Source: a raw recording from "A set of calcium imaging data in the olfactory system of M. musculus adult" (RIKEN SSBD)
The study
In vivo two-photon GCaMP imaging of sensory neurons, their axon terminals in glomeruli, and mitral/tufted cells in adult mice, comparing activity during nasal airflow and during odors at several dilutions.

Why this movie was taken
It is one of a series of odor-mixture trials under periodic or continuous airflow. It shows the olfactory bulb of a living mouse, labelled as mitral/tufted cells (dendrites in glomeruli, inferred; GCaMP variant not recorded). The odor is an amyl acetate + valeraldehyde mixture, 1:100000 (inferred from the file label; proportions unknown), with one artificial sniff per 0.6 s (inferred). Both panels show the same 509 x 24 µm strip, 0.66 µm per pixel. Top: fluorescence in gray, lightly smoothed. Bottom: blurred dF/F against the mean of 41-46 s; black no change, red +30%, yellow +80%, white +150% or more, blue -25%, cyan -50%. There are 188 frames, 0.106 s apart, each the mean of 3 scans, an excerpt from 41.0 to 60.8 s of a 316 s recording. Stimulus times are not recorded; onset of the first of six presentations, about 48 s, is inferred from other trials and unconfirmed here. Motion, bleaching and detector offset are not corrected.

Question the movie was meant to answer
Does mitral/tufted calcium signal change during periodic airflow and around the presumed odor time, and if so where, when and in which direction?

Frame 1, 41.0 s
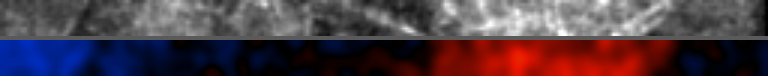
Mitral and tufted cells, the output neurons of the olfactory bulb, are already unevenly active in the first frame. Each typically sends its apical dendrite into one glomerulus, where its tuft receives glutamate from sensory axons that share one receptor type. Periglomerular and other local interneurons inhibit those tufts and can suppress neighbours. GCaMP reports calcium entering the dendrites with synaptic input and spikes, so it follows activity with a lag. In other work, rhythmic airflow without odor also drives sensory neurons, at least partly through their mechanosensitivity (PMC7378796), so artificial sniffs alone can drive the circuit. The experiment asks how that airflow-driven activity changes when a dilute odor mixture arrives.

Here the strip crosses several patches of dense neuropil, probably glomerular tufts, separated by darker gaps, with a few thin bright processes that are probably dendrites. One stretch about 150 µm long, perhaps one large glomerulus or two adjacent ones, averages about 20% above its 41-46 s mean, and it ends sharply at the tissue boundaries, as expected if tufts sharing an input rise together. The neuropil at the far end is about 15% below its mean, while the territory between is near it. The elevated stretch may be caught in a sniff-driven or spontaneous calcium transient; one frame cannot show which, or whether the low region is inhibited or simply between its own peaks.

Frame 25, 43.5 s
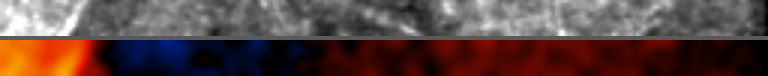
The tufts of the end territory give what is very probably the odor response, about 5 s earlier than the presumed onset. Their calcium climbs from about 5% below the mean at 42.6 s to 60% above at 42.9 s, clears almost completely by 43.2 s, and surges again to about 50% now. These are two separate pulses 0.6 s apart, and the process on the border, probably a dendrite, brightens in both. Two other trials of this odor pair show the same double pulse in this territory at about 49 s. One of them used continuous airflow, so two odor puffs, not sniffing alone, may set the count.

Before this, the large stretch already peaked every 0.6 s, at 41.1, 41.7 and 42.3 s, swinging between about 15-25% above and 18% below its mean, and it continues through the odor. That rhythm is lost in the continuous-airflow trial, so airflow-driven sensory input probably paces it. The adjoining neuropil followed about 0.1 s later, peaking 13-16% above its mean, but during the odor its two peaks only come close to the mean and its trough reaches 18% below. It recurs in the other periodic trial; lateral inhibition or reduced sensory glutamate could cause it.

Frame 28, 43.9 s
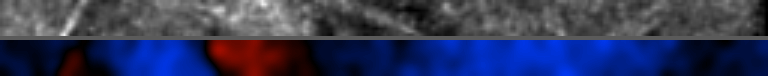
The end territory's tufts finish their second odor-linked pulse. Their calcium falls from about 50% above the mean at 43.5 s to slightly below it at 43.9 s, while the border process is still slightly raised. The first pulse cleared just as fast, so both falls probably reflect input stopping, with calcium then extruded; inhibition is not needed but could help. In the other trials of this odor pair the response also ends after two pulses, which fits a brief odor presentation lasting about 1.2 s.

The adjoining neuropil stays suppressed to the end of the response, reaching about 16% below its mean. The large glomerular stretch drops to about 17% below its mean, an ordinary trough in its sniff-linked rhythm. The territory about 65 µm wide, bounded by darker gaps and plausibly one glomerulus, rises to about 10% above its mean as the odor-driven territory falls. It could be a late or rebound odor effect: the same territory rises about 12% near the end of the response in the continuous-airflow trial, but only about 4% in the other periodic one. Opposite changes in neighbours rule out a uniform brightness artifact.

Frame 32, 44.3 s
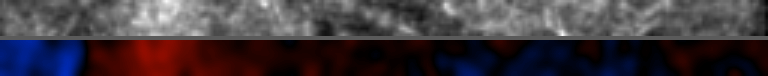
The neuropil beside the end territory is released from its odor-linked suppression and takes a full sniff-driven pulse. It jumps from about 16% below its mean at 43.9 s to 21% above at 44.2 s, higher than its three peaks before the odor, so its rhythm returns within one cycle of the response ending. Release from lateral inhibition, or the return of its usual sensory input, would both do this. In imaging of glutamate on mitral/tufted dendrites, suppressed calcium was nearly always matched by suppressed glutamate (PMC8059884), so inhibition is not the default explanation.

The large glomerular stretch leads this pulse, going from about 17% below its mean to 11% above within 0.1 s, peaking near 44.1 s and back at its mean by 44.3 s. It led the adjoining neuropil by about 0.1 s before the odor too, so the order of drive is unchanged.

The 65 µm territory relaxes to about 4% above its mean. The end territory settles about 10% below its mean. That level is close to where it averaged before the odor, because its two large pulses raise the reference; the low value is therefore mostly not inhibition.

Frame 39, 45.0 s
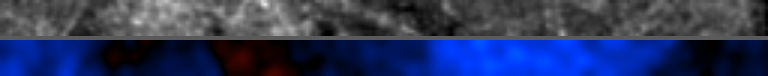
The tufts settle back into the sniff-driven sequence they showed before the odor response. The large glomerular stretch rises from about 14% below its mean to 7% above within 0.1 s at 44.6 s, peaks near 10% at 44.7 s, 0.6 s after its last peak, and sinks to about 22% below by 45.0 s. The neuropil beside the 65 µm territory peaks 0.1 s later, at 15% above its mean, with no trace left of its suppression. The constant lag suggests that each glomerulus has its own sniff phase, probably set by its sensory input and local circuitry.

The end territory keeps this rhythm too: it is about 20% below its mean at 44.5 s and only 5% below at 44.8 s, rising together with the lagging neuropil. It swung by nearly as much at the same delay before the odor, so weak airflow drive continues there and only the odor-evoked pulses have gone. Its average is a few percent lower than before the odor, which mild after-inhibition or adaptation could explain. The 65 µm territory stays within a few percent of its mean and shows no pulse in this cycle.

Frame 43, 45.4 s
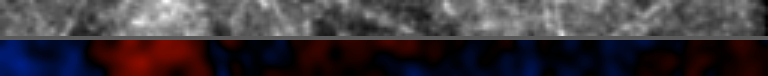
The tufts take up another probably sniff-driven pulse. The large glomerular stretch climbs from about 22% below its mean to 11% above by 45.2 s, holds briefly, and is back near its mean now. It peaks 0.5-0.6 s after its last peak, matching the inferred airflow cycle. The deep trough did not prevent a normal-sized response, so any inhibition there was brief.

The neuropil beside the 65 µm territory again lags, still about 11% above its mean as the large stretch fades. The end territory rises with it, from about 19% below its mean at 45.1 s to 7% below now, as its border process becomes clearer; the shared timing fits weak input arriving at the same sniff phase.

The 65 µm territory makes a small pulse, about 7% above its mean at 45.1-45.2 s, starting while the large stretch is still low. It skipped the previous cycle, so its tufts probably receive occasional input, or brief release from inhibition, and not dependable drive on every sniff. The gaps brighten by a few percent with the large stretch, most simply as out-of-focus neuropil.

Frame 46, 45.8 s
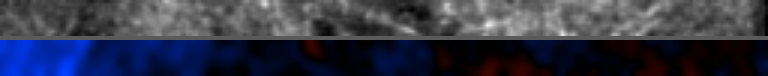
The tufts of the large glomerular stretch empty of calcium and then take up the next probably sniff-driven pulse. They sink to about 20% below their mean by 45.7 s, then return to it within 0.1 s. The fall takes longer than the rise, as expected when calcium enters quickly and clears more slowly. Neuropil just beyond the stretch's outer border changes by only 1-3%, so a frame-wide brightness change cannot explain the trough, and the tissue does not slide sideways by even half a micrometre.

The lagging neuropil drops from about 11% above its mean to 12% below and is only starting to recover, consistent with its later phase. The 65 µm territory changes little after its small pulse.

The end territory sinks to about 18-19% below its mean and stays there as the large stretch recovers, and its border process dims too. This is the trough of its own delayed rhythm: it falls and recovers in step with the lagging neuropil. Withdrawal of sniff input followed by calcium clearance is enough to explain it, and its odor-raised reference makes it look lower.

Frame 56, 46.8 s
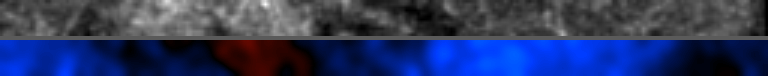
The tufts pass two more probably sniff-driven pulses across the strip. The large glomerular stretch reaches about 14% above its mean at 45.9-46.0 s, falls well below it, rises only about 5% at 46.5 s, and is now about 23% below. Sniff-driven pulses therefore vary severalfold in height without any odor. The lagging neuropil peaks 0.1 s behind in both cycles, about 10% above its mean each time, so the weak cycle is local to the large stretch and not a loss of airflow to the whole field.

The end territory follows the lagging neuropil, about 8-9% below its mean at each crest and 18-21% below in each trough. Its low average mostly reflects the reference raised by its odor response, and its border process reappears at each crest.

The 65 µm territory stays near its mean through both pulses, then begins to rise, about 5% above now, while the large stretch is at its trough. As at 43.9 s, its rise falls in a neighbour's trough, which fits delayed input or release from early inhibition, but it has not done so on most cycles.

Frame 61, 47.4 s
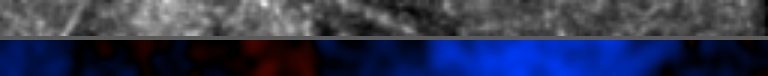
The tufts take another probably sniff-driven pulse, and this cycle shows their order clearly. The large glomerular stretch climbs from about 23% below its mean to 11% above by 47.0 s, then falls to about 18% below. A process in the adjoining dark gap brightens by a few percent, perhaps a dendrite of the same glomerulus or stray light from the neuropil. The lagging neuropil peaks at 47.2-47.3 s, about 13% above its mean, as the large stretch is already clearing.

The end territory is lowest at 46.9 s, about 21% below its mean, and comes within 2-3% of it by 47.2 s. It rises with the lagging neuropil, about 0.1 s after the large stretch, which favours weak sniff drive of its own over a strip-wide focus shift.

The 65 µm territory completes its pulse, about 8% above its mean at 46.9 s, and loses it as the large stretch peaks. It ends only about 3% above its mean in the next trough, too small to call a second pulse, so its tufts probably answer some sniffs and not others.

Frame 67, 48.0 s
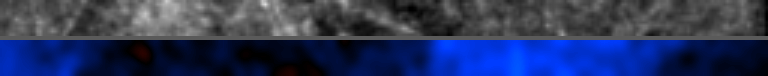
The tufts run through one more probably sniff-driven cycle, a weak one for the large glomerular stretch. It rises from about 21% below its mean to only 6% above at 47.7 s, then clears back to its usual trough by 48.0 s. The lagging neuropil reaches a normal 12% above its mean at 47.8 s and keeps much of it at 47.9 s, so the airflow pulse itself was probably normal and the large stretch's response was smaller. Sensory adaptation or inhibition could vary it.

The end territory bottoms out about 18% below its mean at 47.6 s and recovers to 7% below by 47.8-47.9 s, again in step with the lagging neuropil. The dendrite-like process in the gap brightens at the same time, so shared drive or out-of-focus signal may reach it. The 65 µm territory stays within about 2% of its mean.

The odor expected near 48 s has probably already come and gone: the end territory's double pulse at 42.7-43.8 s matches the odor response of other trials, and nothing like it begins here.

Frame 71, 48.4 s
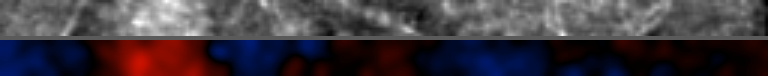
The tufts take another probably sniff-driven pulse that matches the earlier ones. The large glomerular stretch climbs from about 21% below its mean at 48.0 s to 10% above at 48.2-48.3 s, 0.5-0.6 s after its last peak, then returns to around its mean. Its half nearer the gap is about 5% lower than the other half as it clears. That is a small difference between two halves that otherwise rise and fall together, so it is only a weak hint of two adjacent glomeruli.

The lagging neuropil is below its mean until 48.2 s, then rises to about 17% above as the large stretch fades. The end territory recovers from 20% below its mean at 48.1 s to 6% below now, in the same phase. The dendrite-like process in the gap brightens with the neuropil again. The 65 µm territory stays about 3-4% below its mean throughout.

No territory adds a new response around the presumed onset. In two other trials the end territory's odor response begins at about 48.8 s, but this trial showed its counterpart at 42.7 s, so an ordinary sniff cycle here is what a spent presentation predicts.

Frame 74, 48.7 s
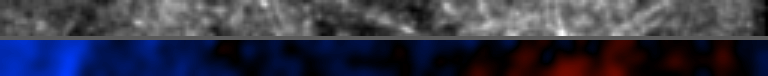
The tufts clear one pulse and begin the next, probably sniff-driven. The large glomerular stretch sinks to about 23% below its mean by 48.6 s, slightly deeper than usual, and rebounds to about 3% above within 0.1 s. Such a fast upswing fits a synchronous volley of sensory input. The half nearer the gap falls deeper, 26% against 19% below, and is about 3% behind on the way up. The difference could mean unequal drive or inhibition across one glomerulus or two, but both halves still move at the same phase.

The lagging neuropil stays about 11% above its mean at 48.5 s, then falls to 8% below as the large stretch rises, keeping its delay. The end territory sinks with it, to about 18% below its mean, as its border process fades. Its decline is opposite to the large stretch's upswing only because it runs about 0.1 s later in each cycle, so neither a special inhibition nor a focus shift is needed.

The 65 µm territory stays within about 3% of its mean.

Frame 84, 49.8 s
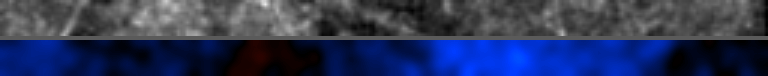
The tufts pass two more probably sniff-driven pulses, and the end territory gives no odor pulse. In the two other trials it had risen to about 65% above its mean by 49.0 s; here it only cycles between about 18% and 4% below. The odor response therefore did not wait for the presumed onset: its counterpart is the double pulse at 42.7-43.8 s.

The large glomerular stretch is about 18% above its mean at 48.8 s and 15% above at 49.5 s, one airflow cycle apart, and sinks to 19% below between and after. Its outer half is a few percent brighter than the half nearer the gap on both crests, a slight gradient of drive. The lagging neuropil holds about 17% above its mean at 49.0-49.1 s and still 12% at 49.2 s, a slightly broader pulse than usual, and then 13% at 49.6 s. The larger crests lie within ordinary cycle-to-cycle variation.

The 65 µm territory stays within about 2% of its mean. The end territory rises and falls with the lagging neuropil, as its border process sharpens and fades.

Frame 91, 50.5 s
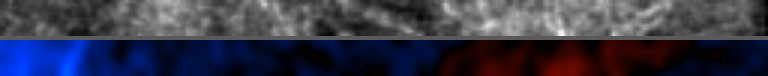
The tufts take another probably sniff-driven pulse and begin the next. The large glomerular stretch climbs from about 19% below its mean to 14-16% above at 50.0-50.1 s, sinks to about 18% below by 50.4 s, and is rising again now. Its crest only matches earlier ones, so no extra drive is needed to explain it. The lagging neuropil peaks at 50.2 s, about 15% above its mean, and keeps some calcium at 50.3 s, its usual delay.

The 65 µm territory produces one of its occasional pulses, about 6-7% above its mean at 49.9-50.0 s, beginning while the large stretch is still low. It then dips to about 5% below and stays there through the next trough. Its drive probably arrives out of phase with its neighbours and fails on most cycles.

The end territory recovers only to about 7% below its mean at 50.1-50.2 s, then falls to about 21% below as its border process fades. That is its usual swing at its usual delay, so weak sniff drive continues.

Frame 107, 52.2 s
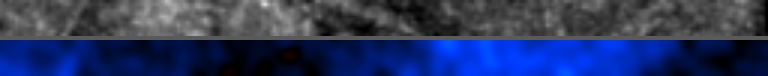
The tufts follow three more probably sniff-driven pulses at the pace they have kept since the first frame. The large glomerular stretch crests at 50.7, 51.3 and 51.9 s, about 19%, 16% and 10% above its mean, and ends about 21% below. The lagging neuropil crests 0.1-0.2 s later each time, at 10%, 5% and 12%. The two do not grow or shrink together from cycle to cycle, which suggests that adaptation or inhibition acts separately in each glomerulus on a shared airflow clock.

The end territory rises to about 3-7% below its mean with each crest of the lagging neuropil and falls to about 18% below in each trough. Its upswings follow the large stretch by about 0.1 s, and the gaps brighten weakly in between. A purely focal or sideways movement of the tissue would not give each territory its own fixed delay, although small axial shifts could add to the swings.

The 65 µm territory lies about 2-5% below its mean for most of the interval and makes no pulse. It does not regularly oppose its neighbours, so these frames give no support for ongoing lateral inhibition there.

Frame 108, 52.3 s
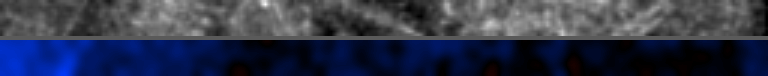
The tufts of the large glomerular stretch begin another pulse, probably sniff-driven. They climb from about 21% below their mean to 3% below within 0.1 s, and both halves recover almost together. This start falls where the 0.6 s airflow cycle predicts, and the speed fits a synchronous volley of sensory input better than slow recovery from inhibition. The dendrite-like process in the gap is clearer again.

The lagging neuropil falls slightly, to about 9% below its mean, as expected if its input comes later in the cycle. The end territory does the same, sinking to about 17% below its mean. The two share a delay of about 0.1 s behind the large stretch, so their decline during its upswing is simply a later phase.

The 65 µm territory stays about 3% below its mean and does not change, which tells us that this sniff has not yet recruited it.

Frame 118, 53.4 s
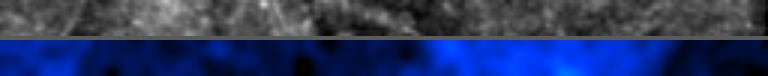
The tufts pass two more probably sniff-driven pulses, both small in the large glomerular stretch. It reaches only about 8-9% above its mean at 52.5 and again at 53.1 s, one airflow cycle apart, and drops to about 22% below by 53.4 s. The lagging neuropil peaks normally, about 10% and 15% above its mean, and keeps its calcium at 52.7 and 53.2 s as the large stretch fades. Weak crests in one territory beside normal ones in its neighbour point to local changes in drive or inhibition, not to weaker airflow.

Almost the whole strip dims at 52.9 s, including the 65 µm territory, about 8% below its mean, and the gaps. These are moments when the separate troughs overlap, but small axial tissue motion could deepen them. The 65 µm territory makes no pulse in either cycle; its dips come in its neighbours' troughs, so lateral suppression by active neighbours does not explain them.

The end territory regains its mean at 52.6 s and reaches about 5% below in the next cycle, in step with the lagging neuropil, so its weak drive varies somewhat between sniffs.

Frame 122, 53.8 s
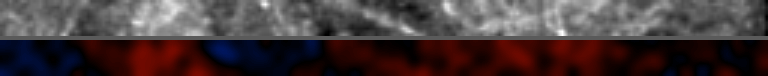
The tufts take another probably sniff-driven pulse. The large glomerular stretch climbs from about 22% below its mean at 53.4 s to 15-16% above at 53.6-53.7 s and has half faded by 53.8 s. Its crest comes about 0.6 s after the last and is nearly twice as high, so the deep trough left the response intact and the two weak crests before it were not a lasting decline. The half nearer the gap is slightly brighter this time, about 17-19% against 12%, the reverse of 48.8 s, so neither half is consistently favoured. The dendrite-like process in the gap brightens most at 53.7 s.

The lagging neuropil is still about 6% below its mean at 53.6 s, then jumps to 9-10% above. The 65 µm territory between the two active regions stays near its mean, at most about 3% below, so it looks darker mainly by contrast and gives no sign of strong lateral inhibition.

The end territory bottoms out about 20% below its mean at 53.5 s and is within 3% of it by 53.8 s, rising with the lagging neuropil.

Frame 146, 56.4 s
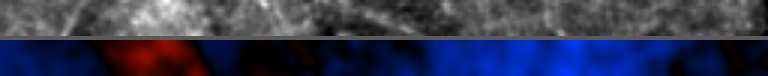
The tufts run through four more cycles of the same sniff-paced sequence. The large glomerular stretch crests at 54.3, 54.9, 55.4 and 56.1 s, about 13-20% above its mean, and falls to about 17% below in each trough, so every 0.6 s cycle is accounted for. The lagging neuropil follows each crest by 0.1-0.2 s, at about 6-11% above its mean for three cycles and then 20% at 56.3 s. That last crest nearly equals its rebound after the odor response, but the end territory makes no odor pulse with it, so it is more likely ordinary variation in drive.

At 56.4 s the lagging neuropil is still about 9% above its mean while the large stretch is 16% below. Signals this different argue for separate sniff phases over shared motion or focus shifts, but the offset is about one fifth of a cycle, not a reversal.

The 65 µm territory makes no pulse and is lowest, about 10% below its mean, at 55.3 s, when the lagging neuropil and end territory are also in a trough. Its dips therefore do not track its neighbours' activity, as lateral inhibition would predict. The end territory swings between about 1% and 19% below its mean every cycle, a steady weak drive.

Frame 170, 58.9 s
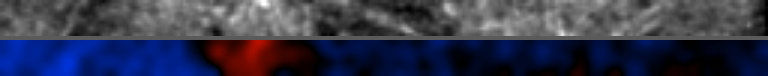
The tufts of the 65 µm territory produce their clearest pulse since the one that followed the odor response. It averages about 9% above its mean at 58.8-58.9 s, and about 15% at its brightest. The lagging neuropil beside it is then about 11% below its mean and the large glomerular stretch is leaving its trough. The rise stops sharply at the territory's borders, so separate glomerular drive explains it better than shared motion. Its few pulses all begin as the large stretch is low, so late sensory input or release from inhibition could cause them, but most cycles pass without one.

The large stretch crests every 0.6 s, at 56.6, 57.2, 57.9 and 58.5 s, about 14-19% above its mean. The highest, at 57.2 s, equals several earlier crests and is no sign of odor drive. The lagging neuropil crests about 12-14% above its mean for three cycles and only 6% in the last.

The end territory reaches within about 1-5% of its mean once per cycle, alongside the lagging neuropil, and sinks to 15-19% below between. It is not lastingly low; its weak airflow rhythm simply rides on a reference raised by the odor response.

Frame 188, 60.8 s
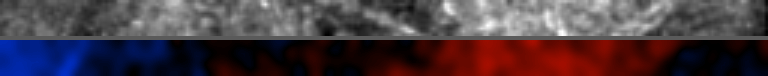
The tufts end the excerpt in the same sniff-paced sequence with which they began. The large glomerular stretch crests at 59.0, 59.7 and 60.3 s, about 13-14% above its mean, falls to about 18-21% below between, and is high again now. The lagging neuropil follows at 59.2, 59.9 and 60.4 s, about 8-13% above its mean. It trails by about 0.1 s, as before and after the odor response, so airflow-driven sensory input probably still paces both with a fixed delay and the odor left no lasting change in their timing.

The end territory crests with the lagging neuropil, about 2-5% below its mean, and sinks to about 18-20% below as the large stretch rises. Its average is within a few percent of its level before the odor, so its low appearance mainly comes from the reference and not from odor suppression. No second odor-like pulse has appeared there since 43.8 s.

The 65 µm territory clears its pulse by 59.1 s and rises by only about 5% at 60.1-60.5 s, so its drive remains occasional.

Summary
Mitral and tufted cell tufts receive glutamate from sensory axons within glomeruli, and local interneurons inhibit them; GCaMP shows the resulting calcium with a lag. Airflow probably paces the tufts throughout. The large glomerular stretch cycles every 0.6 s from about 20% below its mean to 5-20% above it, and the neuropil beside the 65 µm territory follows about 0.1 s later. The end territory carries a weaker rhythm at that same delay. On top of this comes one event that very probably is the odor response, about 5 s before the presumed onset: the end territory gives two pulses, about 60% at 42.9 s and 50% at 43.5 s, and stops by 43.9 s. The lagging neuropil is suppressed through both pulses, then rebounds to 21% above its mean at 44.2 s. The 65 µm territory rises about 10% as the response ends and pulses only occasionally afterwards, most clearly at 58.9 s. The sniff rhythm then continues unchanged to the end.

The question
The movie answers largely yes, but the presumed odor time is wrong for this trial. Calcium changes with periodic airflow in both directions, at a fixed phase in each main territory; the rhythm is lost in the continuous-airflow trial, so heartbeat or uniform flicker does not explain it. Nothing new happens at 48 s. The end territory's double pulse at 42.7-43.8 s matches, in place, shape and duration, the response at about 48.8-50.0 s in two other trials of this odor pair. Odor therefore strongly excites the end territory and, during periodic airflow, lowers the lagging neuropil, while the large stretch keeps its rhythm. Because the 41-46 s reference contains the response, the end territory looks low before and after it; that is not odor suppression. Stimulus times are unrecorded, so the odor assignment remains an inference from matching trials, and axial motion is uncorrected.

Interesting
1. The odor response is two pulses 0.6 s apart, not one sustained burst. The same two pulses occur under continuous airflow, so pulsed odor delivery, not sniffing alone, may set them. I am confident of the pulses and fairly sure that they are odor-evoked. Record valve timing and vary pulse number and airflow independently.

2. The lagging neuropil is suppressed while its neighbour responds (42.8-43.9 s), and the other periodic trial repeats this, but the continuous trial shows no clear dip. Lateral inhibition or reduced sensory glutamate could cause it; imaging of glutamate on mitral/tufted dendrites found that suppressed calcium nearly always came with suppressed glutamate (PMC8059884). I am fairly sure of the suppression, unsure of the cause. Image glutamate and calcium together, then block local inhibition.

3. Territories keep fixed sniff delays of about 0.1 s through and after the odor, and the 65 µm territory answers only a few sniffs, starting when the large stretch is low. I am sure of the delay, less so of the cause of the occasional pulses. Image sensory axon terminals alongside tufts with recorded airflow.

